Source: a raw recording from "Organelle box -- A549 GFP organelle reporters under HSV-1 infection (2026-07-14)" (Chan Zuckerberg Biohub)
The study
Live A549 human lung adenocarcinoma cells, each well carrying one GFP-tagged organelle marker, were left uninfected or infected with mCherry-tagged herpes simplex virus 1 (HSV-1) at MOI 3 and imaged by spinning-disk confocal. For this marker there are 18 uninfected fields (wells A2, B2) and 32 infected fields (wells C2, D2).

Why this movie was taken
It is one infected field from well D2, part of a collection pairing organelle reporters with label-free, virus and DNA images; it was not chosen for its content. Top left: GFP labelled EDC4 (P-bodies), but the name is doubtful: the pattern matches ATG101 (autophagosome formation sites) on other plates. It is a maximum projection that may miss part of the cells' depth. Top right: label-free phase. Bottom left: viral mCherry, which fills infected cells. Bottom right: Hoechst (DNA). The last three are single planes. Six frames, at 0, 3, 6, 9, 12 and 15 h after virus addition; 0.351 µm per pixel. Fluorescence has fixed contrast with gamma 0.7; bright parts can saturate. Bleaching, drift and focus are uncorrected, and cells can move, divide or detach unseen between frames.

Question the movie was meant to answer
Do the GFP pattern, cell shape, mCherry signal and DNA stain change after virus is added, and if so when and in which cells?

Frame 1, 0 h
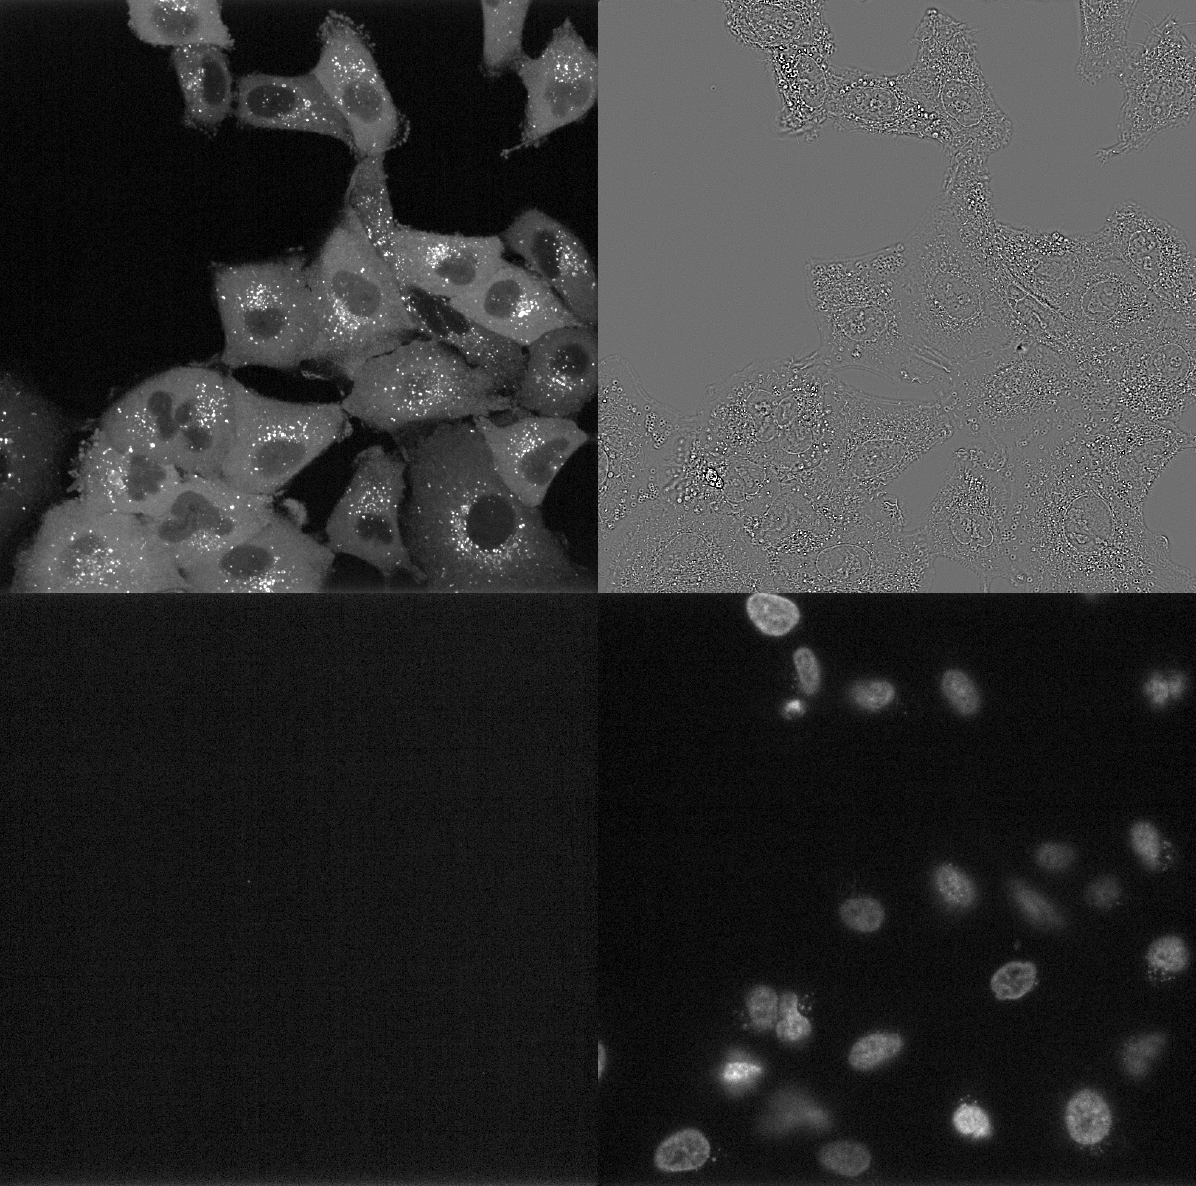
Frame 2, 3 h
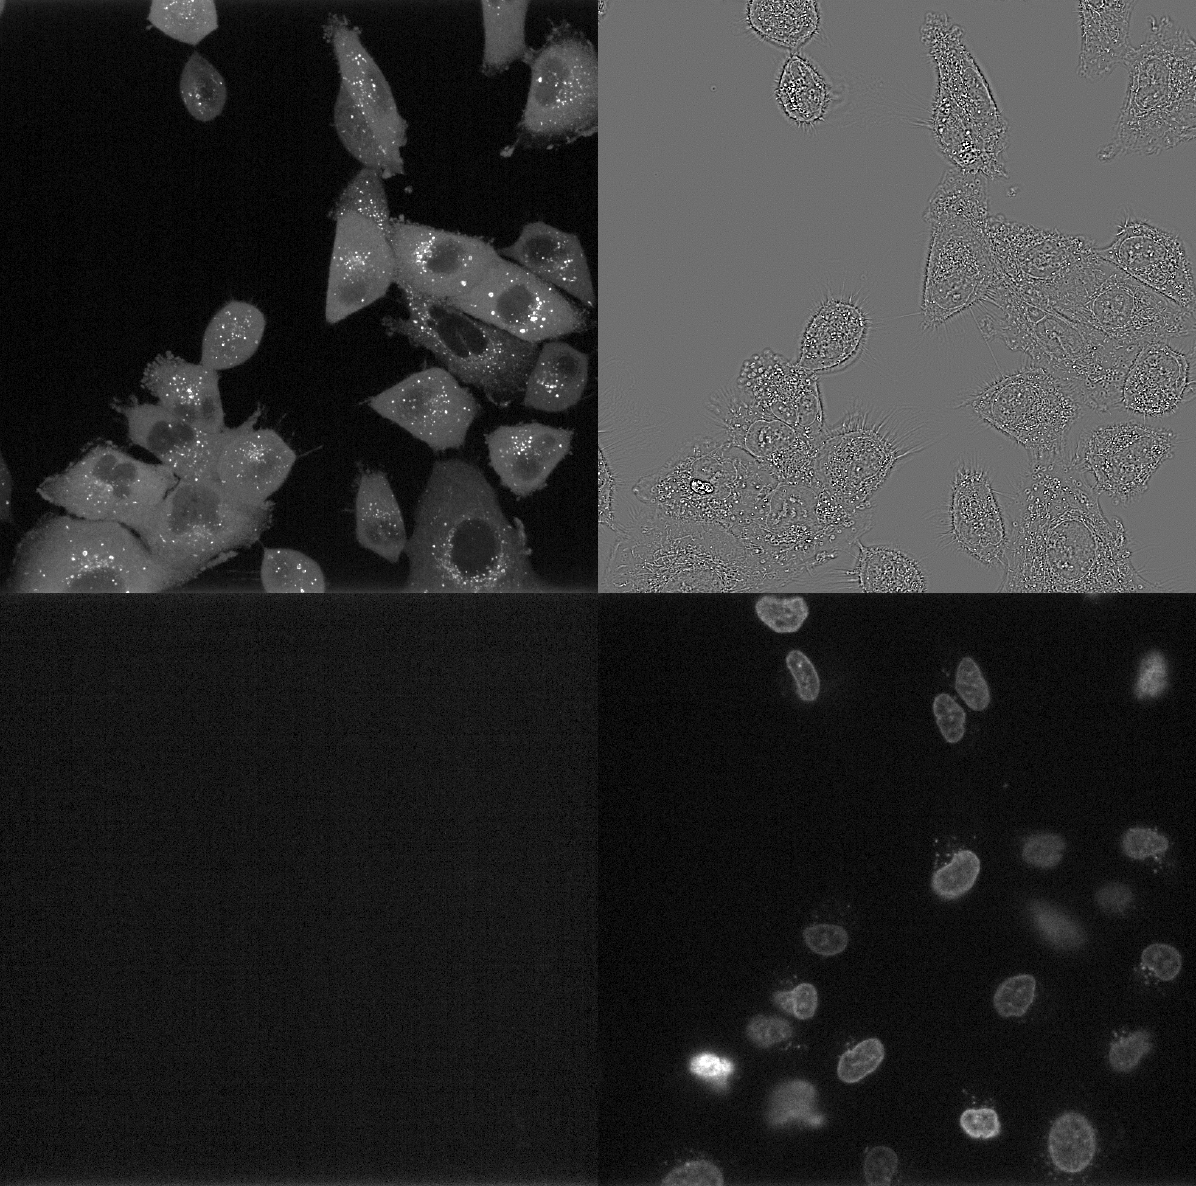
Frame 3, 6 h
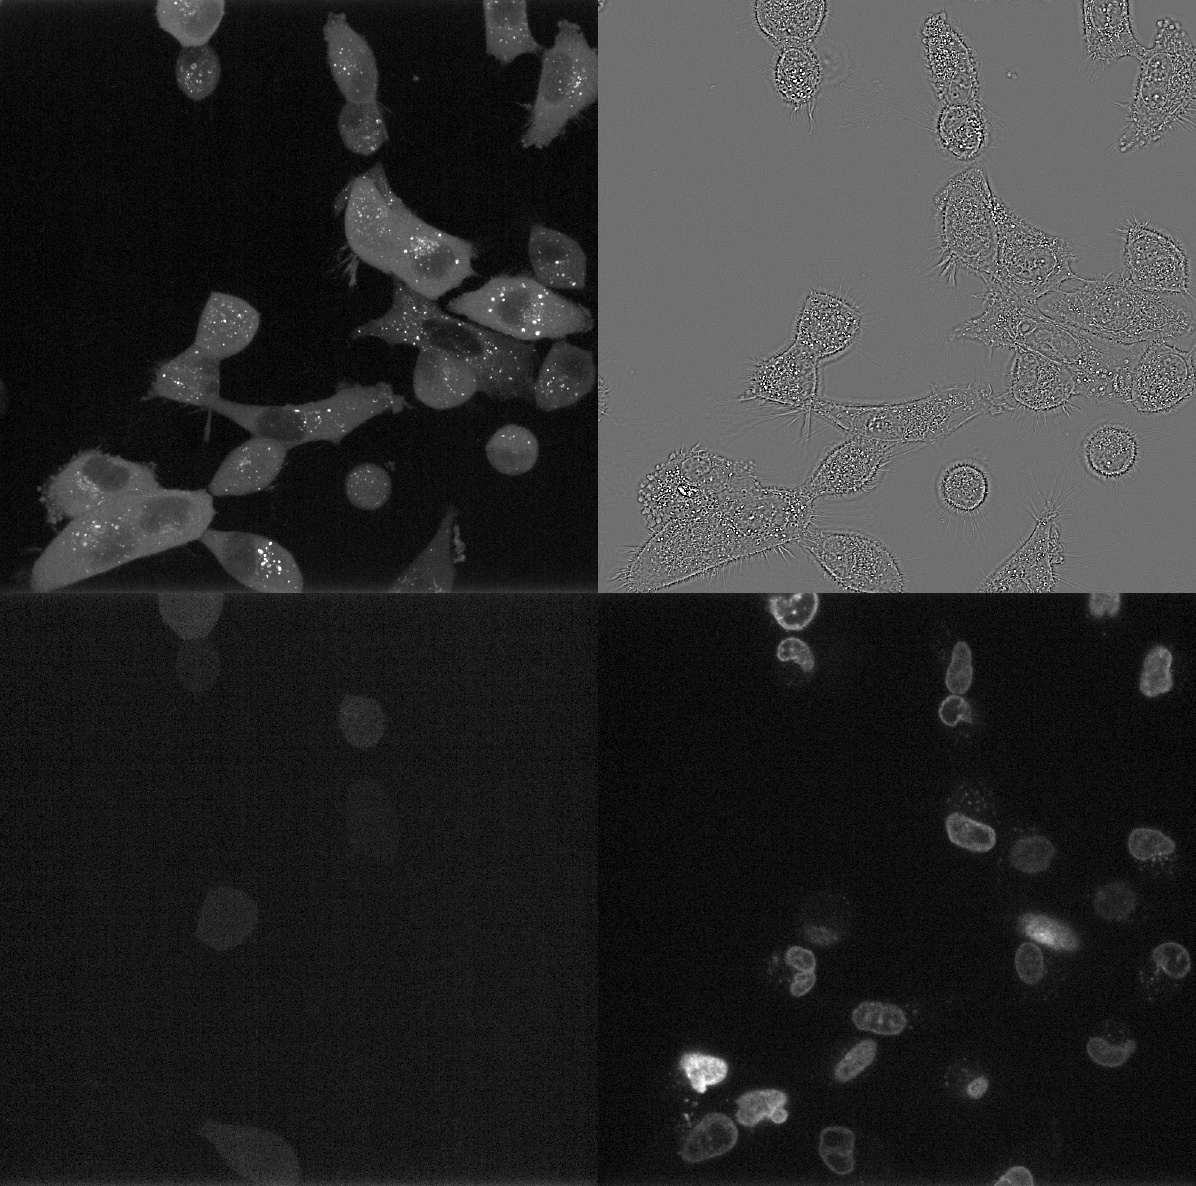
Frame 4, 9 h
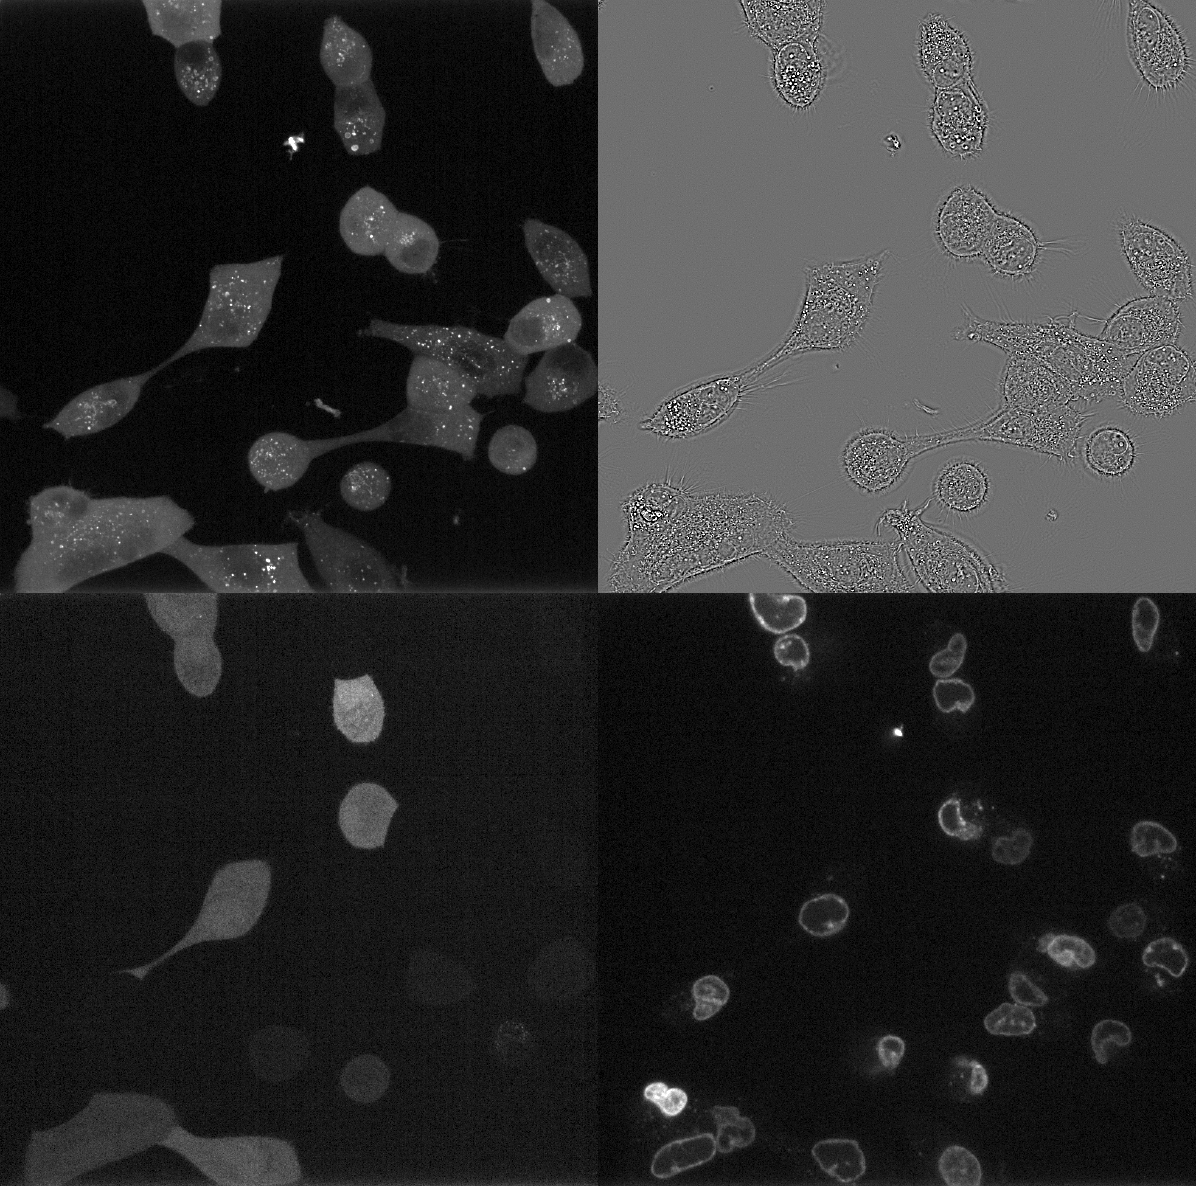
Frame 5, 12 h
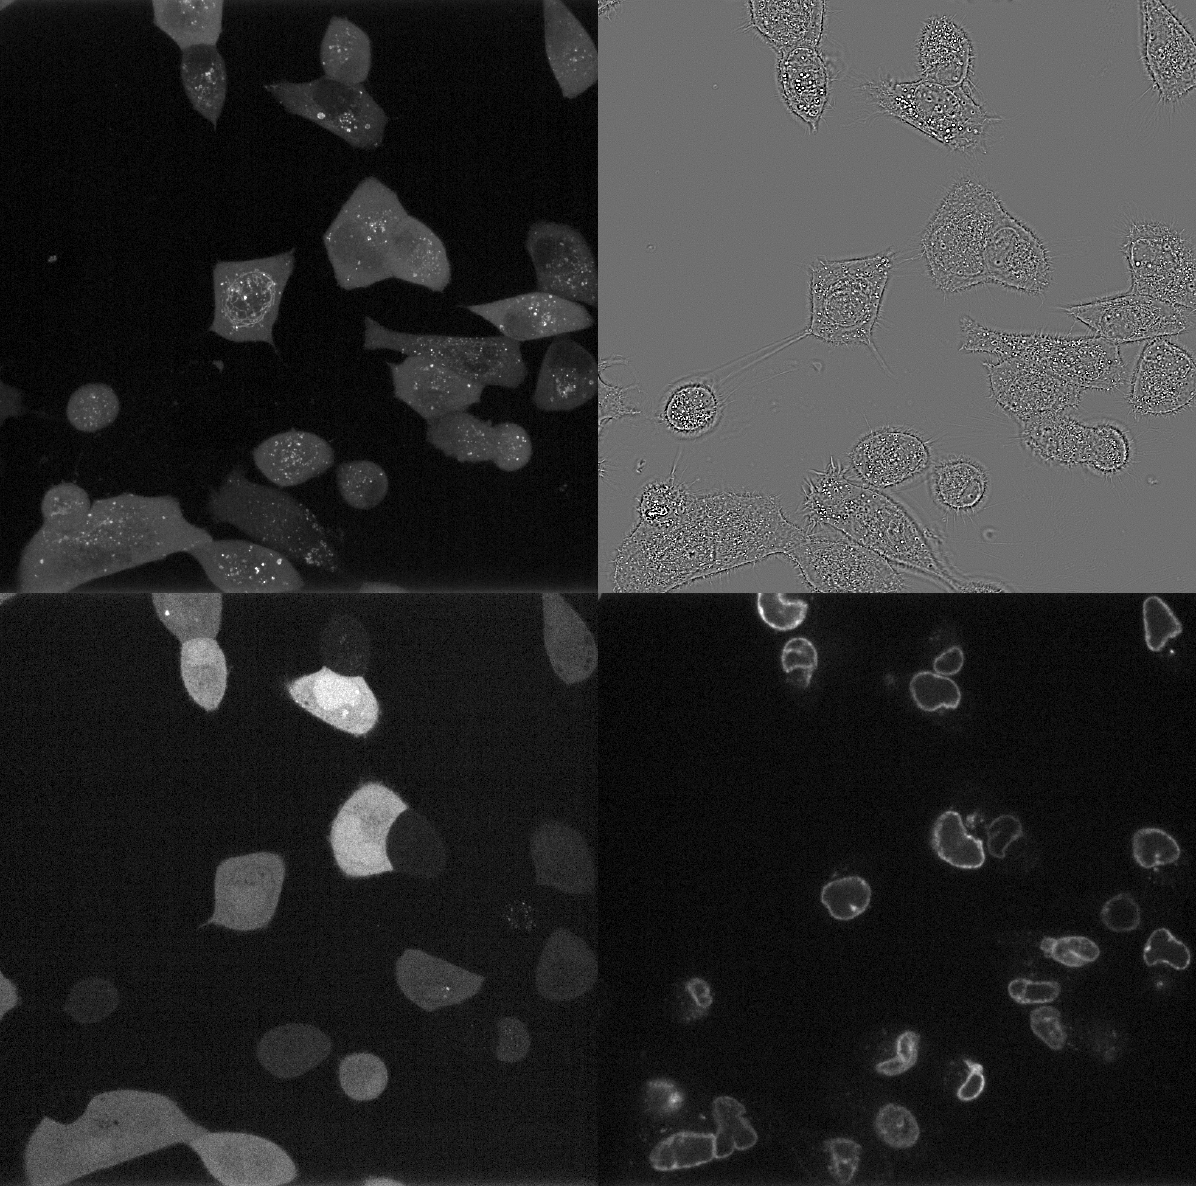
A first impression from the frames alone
Juxtanuclear GFP clusters disperse during infection, partly before mCherry is detectable, while puncta number is kept. Seen: at 0 h most cells crowd GFP puncta to one side of the nucleus. From 3 h several contracted cells have scattered puncta while no cell shows mCherry. The central pair's negative member keeps its cluster at 9 h and loses it by 12 h, as faint mCherry and a Hoechst rim appear. The earlier comparison found the same loss in all three infected fields and in neither uninfected field, with no loss of puncta per cell area. Known: HSV-1 reorganises microtubules and Golgi membranes and counters autophagy through ICP34.5. Inference: the structures may be losing microtubule- or Golgi-based positioning rather than being dismantled. The doubtful marker identity limits interpretation, and contraction alone could redistribute puncta.

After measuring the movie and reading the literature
GFP dots look scattered because infected cells shrink
In three fields of herpes-infected lung cells the bright GFP dots seem to scatter from a cluster beside the nucleus, but they sit closer together in absolute distance, and 55 of 116 infected cells were looser than uninfected cells of the same area, about what chance would give.

What is missing comes first. There is no uninfected well in which cells were made to round up, no three-dimensional position, and no microtubule, centrosome or Golgi marker. The cause is therefore inferred from size-matched comparison in three infected and three uninfected fields, from four wells.

At the start most cells hold GFP puncta on one side of the nucleus, and later infected cells show dots over most of their outline. The first reader saw that correctly. Relative to cell size, spread is 0.064 [0.036, 0.093] higher in mCherry-positive cells than in controls, so the measure can see the effect; against each field's own start the late rise is less certain (+0.067 [-0.021, 0.140]).

In absolute distance the puncta draw together. At the last frame 53 of 65 infected cells have a smaller spread than their field's 0 h median, against 33 of 70 uninfected cells. Smaller uninfected cells look looser too. Compared with uninfected cells of the same area, 55 of 116 mCherry-positive cell-frames are looser, about what chance would give. Contraction is enough to give the late appearance; that it is the cause is inference, because infection itself causes contraction, and very compact uninfected cells are scarce (3 against 87).

The early claim fails. At 3 h none of 64 measured cells is mCherry positive and none of the spread measures rises. At 6 h mCherry-negative cells look looser, but 16 of 28 exceed their match and no field differs significantly. The central pair's late member loosens at 12 h and tightens at 15 h, while its mCherry rises.

"Number kept" holds for density only; counts roughly halve as area falls.

Several results do not fit neatly. Two of three uninfected fields also loosen. In infected cells puncta lie nearer the nucleus than area predicts, already at 3 h by one comparison (-0.126 [-0.267, -0.009]), which opposes dispersal but is not explained by area; nuclear masks from one Hoechst plane could produce it. Puncta also dim, and one uninfected field dims nearly as much, so bleaching stays open.

The maximum projection is itself a likely contributor: in a rounded cell it lays puncta above and beside the nucleus on one plane. Three-hour gaps hide how any single cell changed.

The nearest paper opened reports Golgi scatter in HSV-1-infected endothelial cells over 12-48 h (PMC6992570); another reports microtubule loss through ICP0 (PMC2882321). Nothing new is claimed beyond them. The record reports no such result.

I hold contraction and rounding as the main cause at about 70%. Three-dimensional punctum positions in infected and in chemically rounded uninfected cells would test it.

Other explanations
1) Virus-driven loss of microtubule or Golgi positioning: about 12%. For: ICP0 dismantles microtubules, HSV-1 scatters Golgi, the non-significant 6 h residual (16 of 28 looser than match). Against: pixel spread and nuclear distance fall; 55 of 116 late cells looser than match; mCherry level does not predict Rtop after area (-0.014 per ln red). Untested directly.

2) Projection or dimming: a contributor, about 10% as main cause. Top-25 amplitude falls 181 to 68 in main and 143 to 54 in other3, so a bright cluster fades and flattens; uninfected fall less in B_2_1 (128 to 108) but also fall in A_2_7 (138 to 79), so bleaching cannot be excluded.

3) Segmentation, crowding and drift: about 8%. The central pair was merged by the automatic mask; 2 of 3 uninfected fields drift looser.

4) Marker swap: cannot be settled here. Ring-like puncta and tubules in a few cells suggest membranes rather than P-bodies (inference).

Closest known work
PMC6992570 (opened at passages) is nearest: HSV-1, MOI 3, mouse bEnd.3 cells; GM130 goes from a perinuclear crescent to dispersed fragments at 12-48 h, scored by maximum marker-to-nucleus distance. Same: virus, MOI, crescent-to-scatter look. Differs: Golgi, fixed cells, later, and distance signals spreading there while mean distance falls here.
PMC2882321 (opened at passages): ICP0 bundles and dismantles microtubules in Vero cells. A possible mechanism; no puncta positions in the passages read.
PMC6832731, PMC5378911 (search abstracts only): chromatin marginalisation, matching the Hoechst rim.
PMC9655901 (search abstract only): ICP34.5 and autophagy.
Left as new: nothing claimed. My nine searches found no live tracking of ATG101 or EDC4 puncta positions in HSV-1 infection, but that is absence from a limited search.

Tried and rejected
- Low puncta threshold without edge exclusion caught noise and cell edges; replaced.
- Offset of puncta from nucleus, area-adjusted: no clear change, -0.030 [-0.076, 0.024].
- Distance to nucleus and fraction over nucleus: changes beyond area, towards the nucleus, some at 3 h. Reported, not built on, because Hoechst is one plane and rims alter nuclear masks.
- Automatic labels for named cells mismatched or merged some; central pair re-masked by the mCherry border.
- Shape-restricted DiD: too few cells per field to decide.
- Side sighting: 1 mCherry-positive cell at 12 h has a GFP filament cage around the nucleus, absent at 9 and 15 h. One cell, one frame, not pursued.

